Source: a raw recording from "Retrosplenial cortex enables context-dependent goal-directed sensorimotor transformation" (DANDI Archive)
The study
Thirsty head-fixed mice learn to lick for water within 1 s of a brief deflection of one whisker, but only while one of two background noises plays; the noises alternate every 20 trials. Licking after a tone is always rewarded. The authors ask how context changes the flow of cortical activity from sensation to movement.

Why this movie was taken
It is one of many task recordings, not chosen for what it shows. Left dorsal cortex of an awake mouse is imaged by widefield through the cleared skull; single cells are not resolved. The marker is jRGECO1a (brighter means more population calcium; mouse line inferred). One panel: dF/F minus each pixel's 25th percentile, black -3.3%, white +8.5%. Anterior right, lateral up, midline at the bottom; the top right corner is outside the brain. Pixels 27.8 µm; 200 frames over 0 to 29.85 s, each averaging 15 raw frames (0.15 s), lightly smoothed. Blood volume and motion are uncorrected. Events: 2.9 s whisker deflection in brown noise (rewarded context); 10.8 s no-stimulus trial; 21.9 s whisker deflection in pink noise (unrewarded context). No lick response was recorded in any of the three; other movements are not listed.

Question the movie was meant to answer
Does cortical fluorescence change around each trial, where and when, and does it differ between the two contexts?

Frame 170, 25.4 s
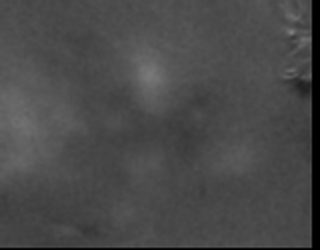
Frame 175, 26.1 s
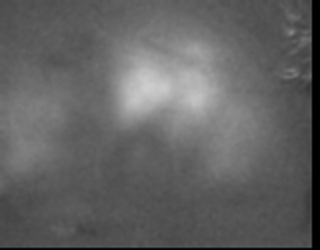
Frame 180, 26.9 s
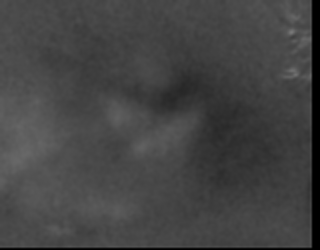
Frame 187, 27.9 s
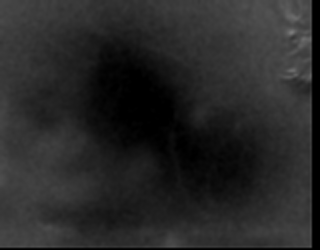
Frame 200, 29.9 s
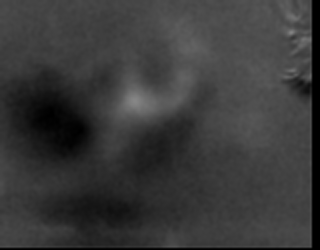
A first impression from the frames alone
A silent territory seems to move from the front to the back of cortex over about 3 s. Frames: a low starts in anterolateral and frontal cortex at 26.9 to 27.2 s and covers barrel and frontal cortex by 27.9 s. It is mainly central at 28.1 s and covers barrel plus posterior cortex by 28.9 s. At 29.9 s it is deepest in posterior cortex, while frontal cortex is back near its usual low level. The notes treat these as separate local silences, but in order they look like one moving down state. Established: slow-wave down states can travel across cortex, usually within tens to hundreds of milliseconds. Inference: a drift lasting seconds in a mouse doing a task would be unusual, and could be areas becoming drowsy or disengaged in turn. Against this, the posterior low is a frequent event that may have started independently, and bursts interrupt the sequence.

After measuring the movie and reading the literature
Cortical quiet spreads backward in steps, once
Near the end of one recording the calcium signal fell first in frontal and mouth-related cortex, then in whisker cortex, then at the back, over about 1.5 s, but in jumps with relapses, and this order was seen in only one of four low periods in that movie.

First, the tests that the moving-silence claim needs. Recurrence went against it: 1 of 4 low epochs in this clip runs front to back, while 3 of 4 start at the back at every threshold tried. No match appears in four other calcium movies, though only two had an eligible wide-area low. Continuity went against it too. Raw 100 Hz frames, later frames, haemodynamic correction, pupil, face and LFP could not be tested.

What is seen: in the last three seconds the signal falls first in frontal and mouth-related cortex (27.15-27.45 s), then in whisker cortex (by 27.9 s), then at the back (28.65 s). Onset correlates with front-back position at -0.81 and survives most settings, but weakens to -0.18 to -0.4 in a few. The first reader's order is therefore right for this event.

It does not slide. The low holds over frontal and central cortex until 28.5 s, then its centre jumps 2.4 mm in one frame. A synthetic low sliding at the same speed over real background never steps more than 0.96 mm and never reverses in seven trials; the real one reverses in 6 of 18 steps. Orofacial cortex rebounds by over 5% at 27.6 s, and front and back are low together at 29.25 s. Averaging to 0.15 s could hide a fast wave within one jump, but would not make the second-scale order.

Some measurements speak for a real order. Independently shifted spatial modes give it in 0.3% of matched episodes (2% either direction), though 17-19% of surrogate clips contain an ordered window under a looser search. In the same mouse's second clip frontal lows lead posterior ones by 0.15-0.3 s, weakly, and jaw cortex leads the back by 0.6 s in the main clip's full traces. The event was picked by eye, so these are leads only.

The calcium-insensitive control reaches the same gradient score by a smooth darkening around its tone/lick trial. Blood or movement may add to the slow decline here, but poorly explains sharp patches that reverse within a frame (inference).

Best explanation (65%, inferred): regional low states that once fell in front-to-back order. Drowsiness is untested. Nearest opened paper: PMC10592480, where frontal cortex of resting awake jRGECO1a mice fluctuates apart from posterior cortex; only this single event's order and timing would be new. The source-paper passages read do not report it.

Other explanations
(a) A real ordered slow sequence, for example arousal falling area by area: about 20%. For: robust gradient, matched surrogate rarity, weak front-leading lags in mouse PB190. Against: one event, stepwise, opposite order in 3 of 4 epochs of the clip, no match in 4 other calcium movies of which only 2 had an eligible episode.
(b) Blood volume or motion as main cause: about 10%; may add to the slow decline. For: no haemodynamic correction; the tdTomato control reaches the same score. Against: control changes are smooth with vessel and edge shading, residual frame-to-frame SD 0.26 versus 0.57; here sharp patches reverse by over 5% in 0.15 s.
(c) Baseline or threshold effect: about 5%. The posterior band started higher at 26.85 s, which may exaggerate its delay; z-scored and median-referenced maps keep the order.
(d) Stimulus response: unlikely; last trial was 5 s earlier (21.9 s). Unlisted movement is untested.

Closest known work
Nearest: PMC10592480 (opened in passages). Same: jRGECO1a wide-field imaging in awake head-fixed mice; at low arousal, anterolateral frontal cortex fluctuates more and decorrelates from posterior cortex. Differs: spontaneous behaviour rather than a task, haemodynamics corrected, no front-to-back silence in the passages read. Left as new: only the order and 1.5 s timing of one event.
PMC9722264 (opened in passages): spontaneous slow waves mostly anterior to posterior (S1 first in 60%). Differs: slow-wave state under anaesthesia, active waves, evoked waves about 30 mm/s.
PMC5401891 (opened in passages): voltage-imaged slow-wave motifs from anaesthesia towards waking, including S to V. Differs: recurring depolarising waves.
PMC7758730 (opened in passages): in task mice 3-6 Hz fluctuations are mainly global and related to engagement. Differs: no slow travelling low in the passages read.
PMC12632314 (not opened; abstract only): optogenetically induced OFF periods in awake mice.

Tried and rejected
Smoothly sliding low (rejected against a synthetic positive control). Fixed lag between areas (mostly zero, but weak front-leading lags in PB190). Repetition elsewhere (none, but only 2 of 4 calcium movies had an eligible episode). Pure blood/motion cause. The surrogate of a check failed to detect the real event and is discarded; a check replaces it.
Not possible here: raw 100 Hz frames, frames after 29.85 s, haemodynamic correction, pupil or face data, LFP.
Processing: 0.15 s averaging cannot create a 1.5 s order but could compress a fast wave (over about 16 mm/s) into one jump, so fast propagation inside a step is not excluded. Per-pixel 25th-percentile subtraction can shift threshold crossings. The clip ends mid-event. Projection from one surface view hides depth.

